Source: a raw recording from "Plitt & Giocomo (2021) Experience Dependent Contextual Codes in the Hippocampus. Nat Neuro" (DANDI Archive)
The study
Head-fixed mice run virtual linear tracks whose appearance can be blended between two extremes (morph 0 and morph 1), while hippocampal CA1 is imaged by two-photon microscopy through a cannula. It asks how prior experience of the tracks shapes how CA1 represents position and context. R3, a male CaMKII-cre mouse, is in the 'rare morph' group, trained largely on the extremes.

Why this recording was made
It is one of many sessions and was not chosen for what it shows. Excitatory cells in the pyramidal layer express GCaMP6f (viral, Cre-dependent), brighter when calcium rises as a neuron fires. Left: fluorescence. Right: same field, rise above each pixel's clip median divided by local noise; active cells are bright spots, fine speckle is noise. The clip is 44.95 s late in the session, 140 frames, about 0.32 s each (5 raw frames averaged, then smoothed over neighbouring frames, so fast events are blurred). Pixels binned 2x2; frames rigidly aligned; scale not recorded. Lap 95 (morph 1) ends at 0.9 s; lap 96 (morph 0) 2.8-16.9 s; lap 97 (morph 1) 27.7-39.8 s; lap 98 (morph 1) from 41.8 s. Reward 35.3 s (303 cm). Licking 6.9-13.8 and 31.3-36.8 s.

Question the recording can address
Which cells brighten, when, and how does this relate to track position, track type, running and reward?

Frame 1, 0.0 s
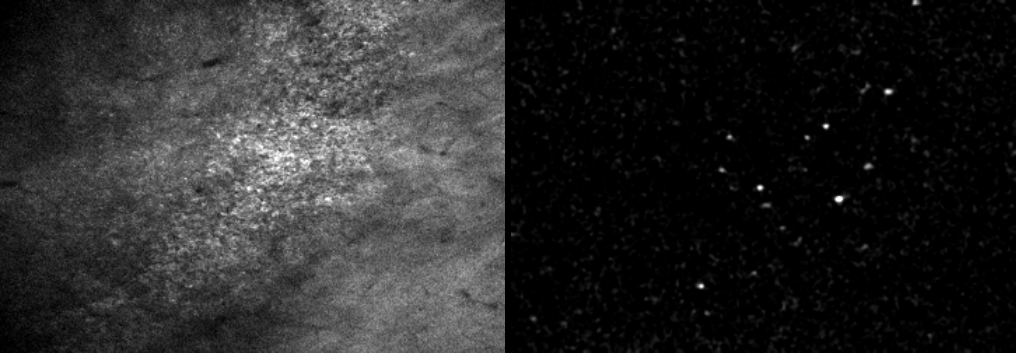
The tissue is the pyramidal layer of dorsal CA1, a thin sheet of densely packed excitatory neurons whose GCaMP6f brightens as spikes let calcium into the soma. The curved sheet crosses the flat focal plane as a granular diagonal band of cell bodies, so the smoother flanks are probably mostly neuropil of the layers above or below. From other work, many CA1 pyramidal cells are place cells: CA3 and entorhinal inputs, under strong local inhibition, drive each to fire in a restricted stretch of a track and often in only one context. In this mouse, trained mostly on the two extreme tracks, the test is whether the morph 0 and morph 1 laps recruit different cells, and what running, licking and reward add.

The mouse is now in the last second of lap 95, on morph 1. Roughly ten somata, scattered through the band, stand above their own baselines, two or three of them strongly, while the hundreds around them stay near theirs. Such sparse, spatially intermixed firing suits a population coding the track's end, with neighbouring cells not sharing fields. GCaMP6f decays over hundreds of milliseconds, so some glow may reflect spikes fired earlier, and one frame cannot separate position from running or context.

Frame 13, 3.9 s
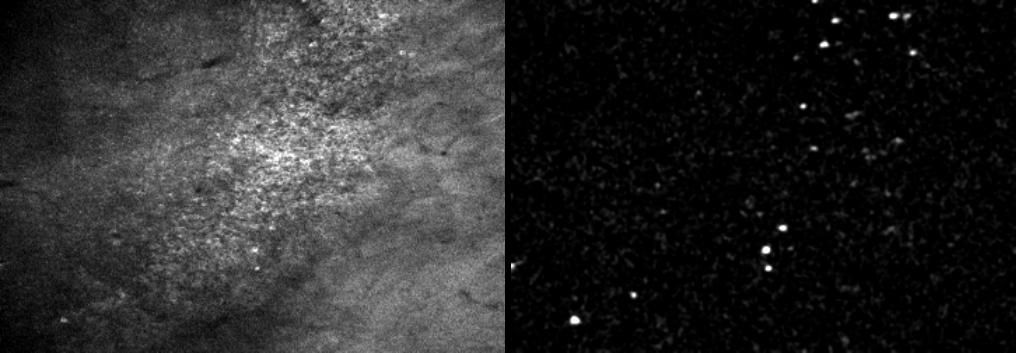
CA1 hands over its active ensemble as the mouse leaves lap 95 and starts lap 96 on morph 0. At the end of lap 95, one central soma brightens further until 0.6 s, joined by a second to its left, and both fade once the lap stops. In the gap few cells stand out, and by 1.9 s essentially two dominate, one near the band's upper end and one at its lower end. The upper soma stays bright through 2.6 s and is gone by 3.2 s, so it probably fired repeatedly. The mouse keeps running at about 65 cm/s throughout, so this is not rest activity; the cells could signal the transition, or time or distance since the lap ended.

A few central and lower-band cells join from 2.3 s, before the track appears. Once lap 96 begins, a lower-band neuron lights up at 3.2 s and remains bright at 3.9 s, when about a dozen somata are active. None of the strong cells from 0.0 s is among them. This turnover fits place cells with fields at the track start, but position and morph changed together.

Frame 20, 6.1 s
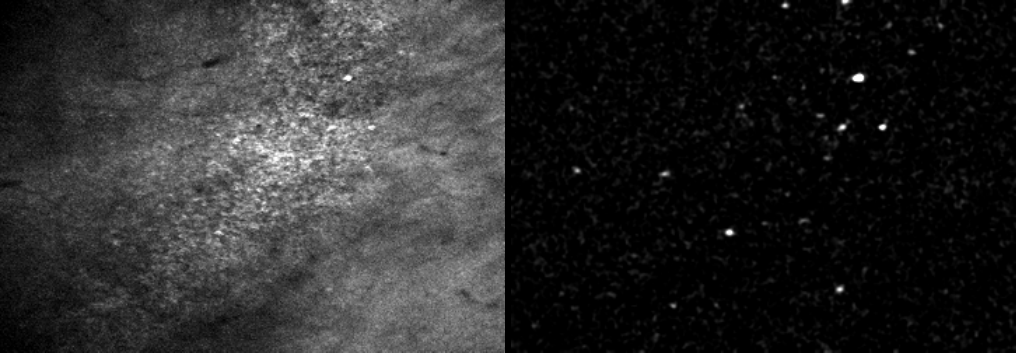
CA1 runs through a succession of briefly active neurons early in lap 96, as expected if the mouse is crossing one place field after another on morph 0. The strong lower-end neuron of 3.9 s is already fading at 4.2 s, while an upper-band neuron brightens to a peak near 4.5 s and is gone by 5.5 s. A central soma takes over from about 4.5 to 5.2 s, then a different upper-band neuron appears at 5.5 s and dominates at 5.8 and 6.1 s. By 6.1 s, none of the strong cells from 3.9 s remains bright.

Each transient lasts roughly 1 to 1.5 s, lengthened by GCaMP6f decay and smoothing, so true firing was probably briefer. The order jumps around the band, arguing against a wave spreading through tissue. A sustained running signal alone would not explain this turnover, but a code for elapsed time could. Licking has not begun, so it is not the trigger.

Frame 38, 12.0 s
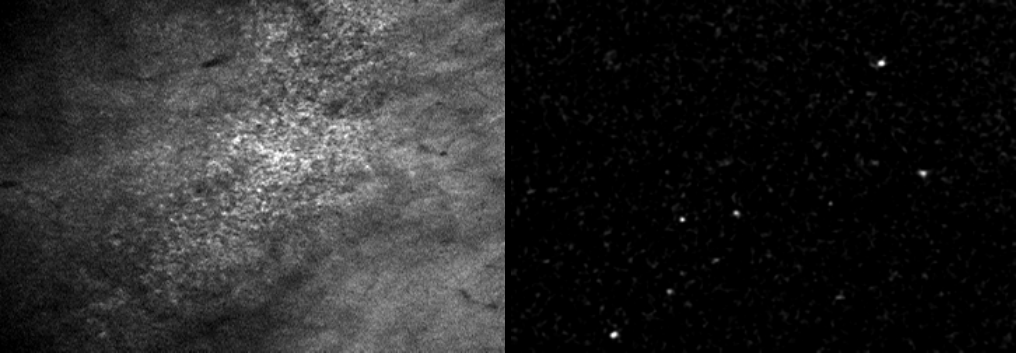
CA1 keeps replacing its active neurons while the mouse slows and licks along lap 96, from 6.9 s onward, and fewer are active at a time. The upper-band neuron of 6.1 s has dropped out by 7.1 s, when a central soma and one on the left flank dominate. Three other somata lead at 9.1 s, and by 10.0 s only two of these remain. A lower-band neuron, faint at 10.0 s, peaks by 11.0 s and is nearly dark at 12.0 s, when a different upper-band soma is bright.

No broad recruitment follows lick onset; the active set roughly halves as speed falls from about 60 to 11 cm/s. In other CA1 recordings firing rises with running speed (PMC6029848), so slowing, and crossing fewer fields per second, may both contribute. No strong neuron stays bright throughout the bout, so these cells are not simply reporting licking. Licking without a logged reward probably reflects anticipation, which could still modulate some cells.

A right-side neuron stays bright from about 5.8 to 8.4 s, longer than most, as expected if the slowing mouse takes longer to cross its field.

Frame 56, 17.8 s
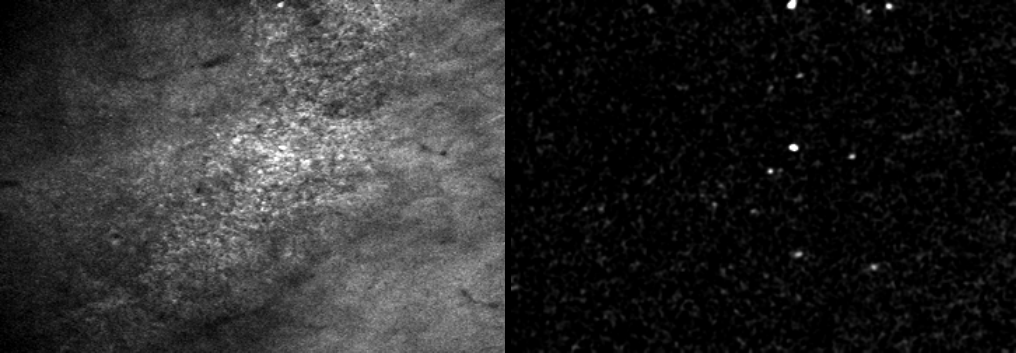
CA1 continues its turnover of active neurons through the end of lap 96, recruiting more of them after licking stops at 13.8 s and the mouse speeds up. At 12.9 s only one central soma is strong. A lower-end neuron active at 12.0 s is almost dark then, bright again at 13.9 s and gone by 14.9 s, and a lower-band neuron that peaked near 11 s also fires again at 14.2-14.6 s. The mouse has moved some 40 cm further on by then, so a single narrow place field does not explain either cell.

At 15.8 s ten or more scattered somata are bright, led by an upper-band neuron that is fading by 16.8 s as others take over. Speed rises from about 12 to 33 and then 47 cm/s over this stretch, which could raise drive and bring more fields per second; fields clustered near the track's end remain possible. No reward is logged here, so delivery cannot explain it.

At 17.8 s, after lap 96 has ended, a soma at the band's upper end and a central one dominate. Neither was strong at 16.8 s, so leftover calcium does not explain them. The mouse is still running at about 47 cm/s, so they more likely signal the transition than rest-related reactivation.

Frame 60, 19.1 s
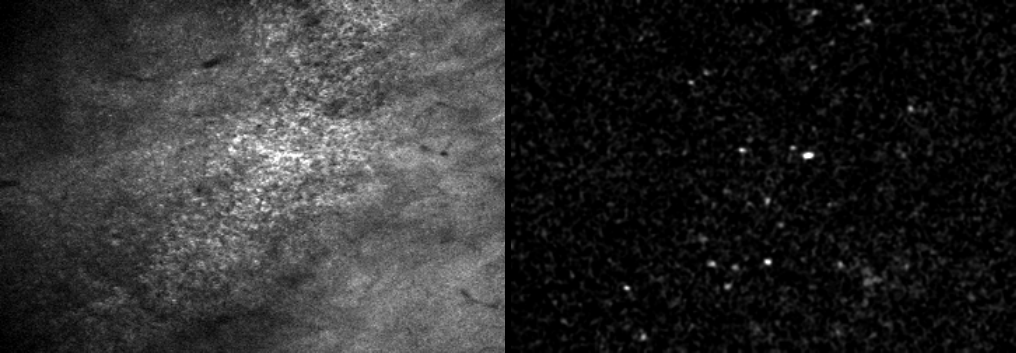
CA1 keeps swapping its active neurons off the track, between lap 96 and a lap 97 that does not begin until 27.7 s, while the mouse runs on at about 50 cm/s. The upper-end soma of 17.8 s is nearly gone by 18.4 s, though its place at the field edge makes that drop less certain. The strong central soma dims more gradually, as expected if firing stops and GCaMP6f decays. A lower-band neuron appears at 18.4 s and strengthens by 18.8 s, when a second central soma lights up beside the fading one and then dominates at 19.1 s. Their staggered onsets argue against one synchronous burst.

Turnover by itself is therefore weak evidence for track place fields; elapsed time, distance run or internally generated activity could also drive it. In running rats on a treadmill, CA1 cells do mark elapsed time or distance (PMC10712950). Replay during sharp-wave ripples is unlikely, since ripples accompany immobility, consummatory behaviour and sleep (PMC5263253). A diffuse glow on the lower right flank at 19.1 s exceeds a small brightening of the whole field, so it may include neuropil calcium.

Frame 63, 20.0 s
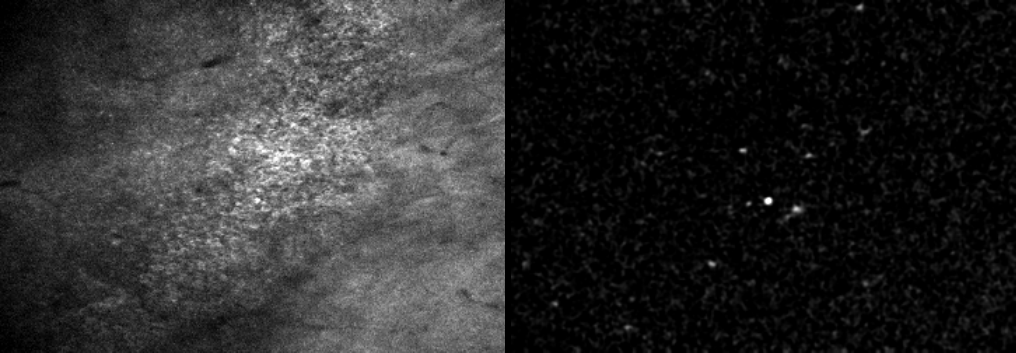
CA1 narrows its off-track activity to one dominant neuron as the cells active at 19.1 s fall quiet. The lower-band neuron dims by 19.4 s and is gone by 19.7 s, while the strong central soma holds until 19.4 s and then fades over about 0.6 s, a pace expected of GCaMP6f once firing stops. A soma lower in the central band, barely visible at 19.1 s, brightens by 19.4 s and is still intense at 20.0 s, bright enough to stand out in the raw fluorescence, so it probably fired a sustained burst or repeated ones.

A weaker spot beside it rises at the same time but fades first, suggesting a separate cell. On its other side, an elongated signal emerges by 20.0 s, perhaps a dendrite or an out-of-focus neuron. The lower-flank glow shrinks in place, but the whole field dims slightly too, so neuropil calcium is only one reading. The mouse is running at 50-60 cm/s with no track position logged, so this handover needs locomotion at most, not a track traversal; what orders it remains open.

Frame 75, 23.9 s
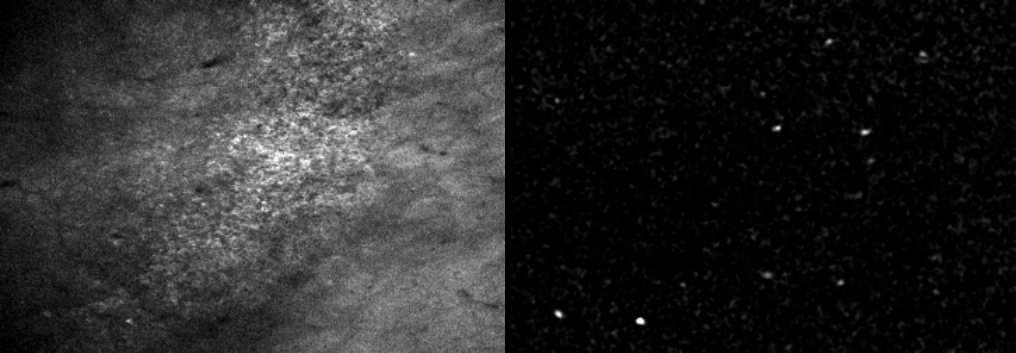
CA1 recruits other neurons while the mouse runs on off the track, so the narrowing at 20.0 s was brief. By 20.7 s the dominant central soma has nearly faded, and about five upper-band or right-side sites stand out together; the strongest is almost gone by 21.3 s while others outlast it. This near-simultaneous onset could reflect shared excitatory input. A sharp-wave ripple is an unlikely source, because the mouse is running at 61-66 cm/s, and the smoothing hides true synchrony.

The elongated signal beside the faded soma becomes a compact, intense one through 22.0 s, so it was probably a neuron beginning to fire rather than an isolated dendrite. It dims at 22.6 s, rebrightens at 23.3 s and is gone by 23.9 s; a right-side neuron likewise dips at 23.3 s and returns. Such rebounds suggest renewed firing rather than slow calcium clearance. An upper right-side neuron leads at 23.0 s, and by 23.9 s two lower-end neurons do. Lap 97 has not begun, so track position cannot explain this; steady running is shared by all the cells, so their succession needs another signal, such as elapsed time or distance run.

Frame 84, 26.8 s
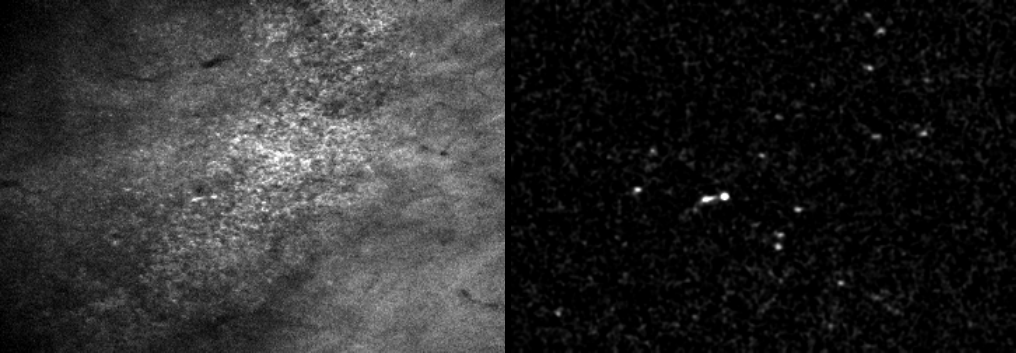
CA1 falls almost silent between laps, then recruits a new set of neurons before lap 97, although the mouse runs at about 60 cm/s throughout. One of the lower-end neurons is weak by 24.6 s, when a right-central soma briefly dominates, and by 25.2 s only the other lower-end neuron stands out clearly. That cell stays detectable through 26.5 s, so it probably kept firing through the lull. Slowing cannot explain the silence; weaker excitatory drive away from track cues, or stronger inhibition, could.

By 25.9 s several scattered neurons are active, and in the lower central band one soma fades as two close neighbours peak at 26.5 s. A central soma also appears then and stays intense at 26.8 s, when an elongated signal with a thin tail lights up beside it. Its later onset suggests a second neuron with part of its dendrite in focus, though a process of the first cell remains possible.

That central soma, and a left-central one bright at 26.2 s, both fired as lap 96 ended (16.5-17.5 s), so off-track and track-end activity share some cells. Lap 97 is still 0.9 s away, and running does not start here; anticipating the track or spontaneous fluctuation are guesses.

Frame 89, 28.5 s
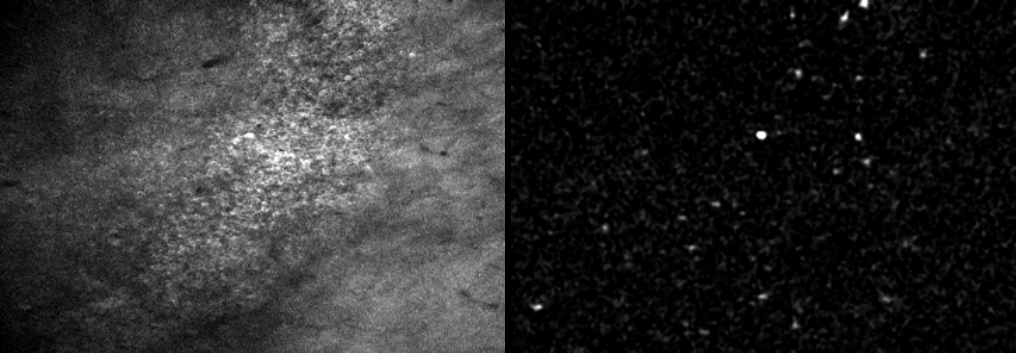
CA1 replaces its leading neurons across the start of lap 97 on morph 1 (27.7 s). In the central cluster, the elongated signal strengthens by 27.2 s and outlasts the intense soma beside it, which is faint by 27.5 s; this favours a separate neuron over a process of that soma. A third, adjoining soma then peaks around 27.8 s and outlasts it in turn. Neighbours firing in succession could share input or coincide by chance.

An upper-central soma lights up at 27.2 s and another above it at 27.5 s, too early to be purely driven by track position, though smoothing blurs these onsets. As both fade, a different upper-central neuron appears at 28.1 s and dominates at 28.5 s, joined by a right-side soma and two at the upper end.

At this stage of lap 96 a lower-band neuron led instead, and across all active cells the two lap starts show no resemblance. That fits context tuning, but lap 96 followed a 1.9 s gap and lap 97 one of 10.8 s, so time or distance run since the last lap could also set which cells begin a lap.

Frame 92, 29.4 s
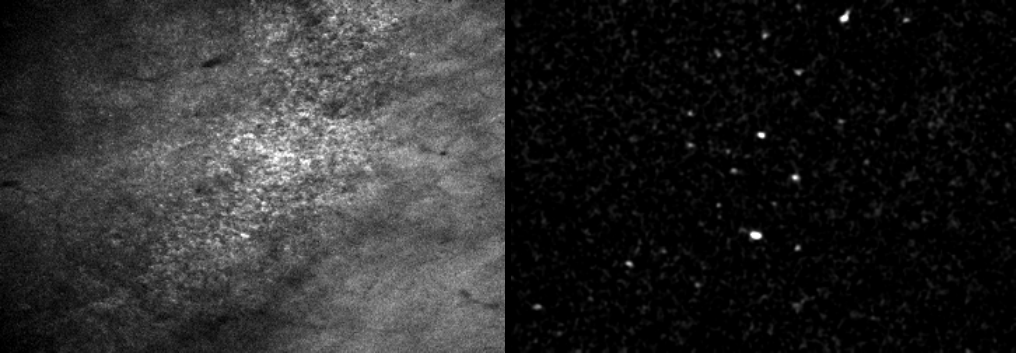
CA1 hands over its leading neuron early in lap 97, on morph 1, as expected if the mouse leaves one place field and enters another. The upper-central soma that dominated at 28.5 s stays intense through 29.1 s and dims by 29.4 s. Meanwhile a lower-central neuron switches on at 29.1 s and is bright enough by 29.4 s to stand out in the raw fluorescence, with a weaker central soma rising alongside it. The overlap may reflect adjoining fields, or GCaMP6f decay in the first cell.

Transients differ even within this second: a right-side soma fades by 28.8 s, just as one above it peaks and then weakens by 29.1 s, whereas one upper-end neuron stays bright throughout. Running speed, about 70 cm/s, is shared by all the cells, so these differences more likely reflect field width, spike number or field location. The briefly active upper neuron is the one that led lap 96 at 5.8-6.1 s; there it fired near 200 cm, here near 70 cm, as remapping between the two tracks could produce. Licking has not begun, so it cannot have triggered this handover.

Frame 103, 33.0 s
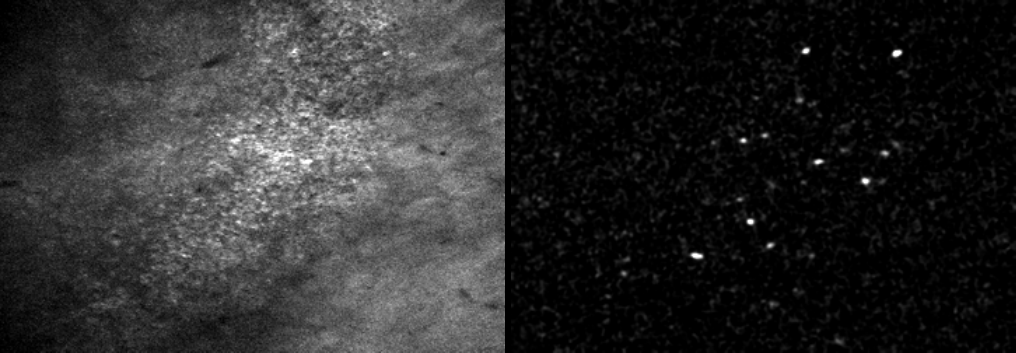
CA1 narrows to one dominant neuron in mid-lap 97, then recruits a wider set as the mouse slows and approaches the reward on morph 1. The lower-central cell of 29.4 s stays bright through 30.1 s but is gone by 30.7 s, when a central soma appears; that soma dominates an otherwise quiet layer at 31.0 s, near 200 cm, still leads at 31.7 s and is weak by 32.3 s. It starts before licking (31.3 s) and fades during it, so licking is an unlikely driver; a place field fits better.

Several right-side and lower-band cells are active by 31.7 s, but most have dimmed by 32.3 s. Others strengthen across successive frames to 33.0 s, including a lower-central neuron distinct from the 29.4 s leader, and by then about eight somata stand out. Unlike on lap 96, recruitment widens soon after lick onset, and it does so while speed falls from 70 to about 29 and then 18 cm/s, so faster running cannot be the cause. Fields clustered ahead of the reward or reward anticipation could explain this; delivery cannot, being 2.3 s away.

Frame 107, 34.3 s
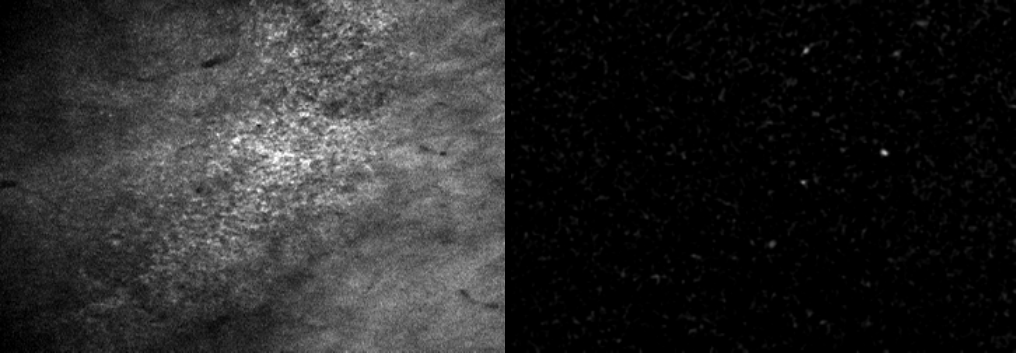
CA1 first exchanges members within the ensemble recruited before reward, then quiets as the mouse slows and keeps licking on lap 97. Between 33.0 and 33.3 s, one right-side soma fades while its neighbour above strengthens and a lower-end neuron switches on. The lower-central neuron fades by 33.6 s, while the two upper-band neurons last longer. These staggered changes fit overlapping place fields, and they argue against a single anticipatory signal shared by every cell.

The later loss is more abrupt: a central soma intense at 33.6 s is almost dark by 34.0 s, along with several others, and only the right-side neuron still stands out at 34.3 s. The mouse is close to stopping, with speed averaging 18 cm/s before 34 s and 6 cm/s after, so weaker drive and no new fields being entered would both quiet the layer. The whole field also dims by about 2%, but the cells fall against their own surroundings too, so the quieting is real. Reward is still 1 s away, so delivery cannot have caused it.

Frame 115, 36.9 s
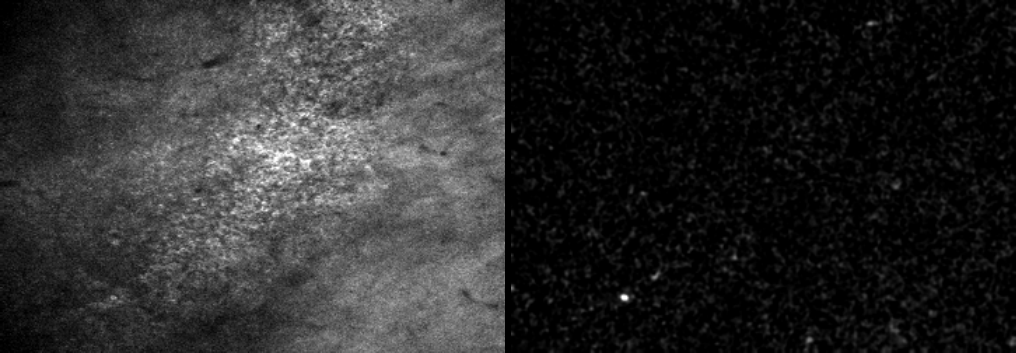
CA1 recruits a small ensemble just before reward, then quiets to one new neuron as the mouse finishes licking. The right-side neuron of 34.3 s strengthens to stand out even in raw fluorescence by 35.2 s, so it was already firing before reward (35.3 s) and delivery cannot have started it. A lower-band neuron also precedes reward, at 34.6 s. A lower-central soma rises by 34.9 s, probably also before delivery; a lower-end one is bright by 35.2 s, and smoothing blurs whether its onset comes first.

No widespread recruitment follows reward: the right-side and lower-central neurons fade from 35.6 s and are nearly dark by 36.5 s, while the lower-band site persists only weakly. The mouse has almost stopped, averaging 6 cm/s and staying at 303 cm, so it probably pauses to drink, and the lull fits an animal entering no new fields. The earlier cells fit place fields near 303 cm or reward anticipation. A different lower-end soma, faint at 36.5 s, dominates at 36.9 s as licking ends and running resumes. It could signal reward aftermath, renewed running or the next position; one lap cannot distinguish them.

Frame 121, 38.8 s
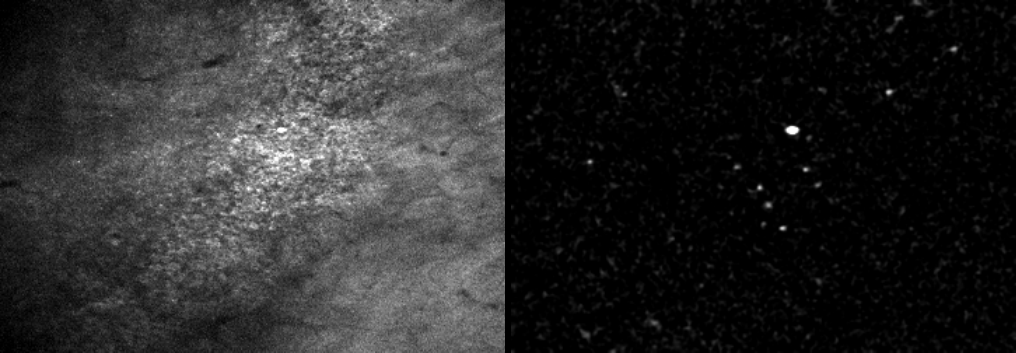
CA1 widens its active ensemble again once licking ends (36.8 s), as the mouse accelerates through the last stretch of lap 97. The lower-end soma of 36.9 s stays strong through 37.5 s and is gone by 38.2 s. Upper-band and central cells join from 37.2 s, and about ten somata stand out by 38.2 s. Similar widening followed licking on lap 96, where no reward was logged, so reward is not required. Speed rises here from about 6 to 44 and then 62 cm/s, so resumed running fits, as do fields clustered near the track's end.

Two handovers occur between close neighbours. A central soma fades by 38.2 s as one just above it switches on, which is bright enough by 38.5 s to stand out in raw fluorescence; a lower-central pair follows the same order. Shared input or chance proximity could explain this. By 38.8 s the new central soma dominates while most others dim. It is not the cell that led the end of lap 95, likewise morph 1, but three weaker neurons active at 38.8 s, near 385 cm, were also active at 0.0 s, at 392 cm, as expected of place cells returning to the same stretch.

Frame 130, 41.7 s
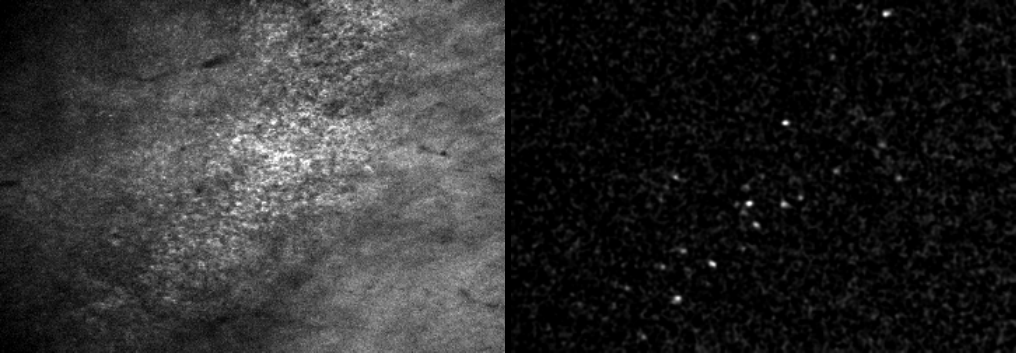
CA1 replays, cell for cell, much of the sequence that closed lap 95 as lap 97, also morph 1, ends at 39.8 s. The central soma that led at 38.8 s fades through 39.8 s, while a close neighbour brightens by 39.5 s and a third leads from 39.8 to 40.1 s before dropping out. That third soma is the one that led the last second of lap 95.

By 40.7 s, two upper-band somata and one right-central soma lead, and the upper-end cell stays bright through 41.4 s, dimming by 41.7 s. Both upper-band cells also fired in the gap after lap 95, as did the central soma strong at 41.4 s and several lower-band cells that join by 41.7 s. Ensembles at the same delay after the two laps correlate at up to 0.8, whereas those after lap 96 correlate at below 0.3 with either, and its upper-end soma was a different neuron. A general transition signal therefore does not fit. The sequence could be tied to the morph 1 track, to reward outcome (none logged on lap 96), or to time or distance run since the lap ended; the mouse keeps running at about 61 cm/s, so it is not rest activity.

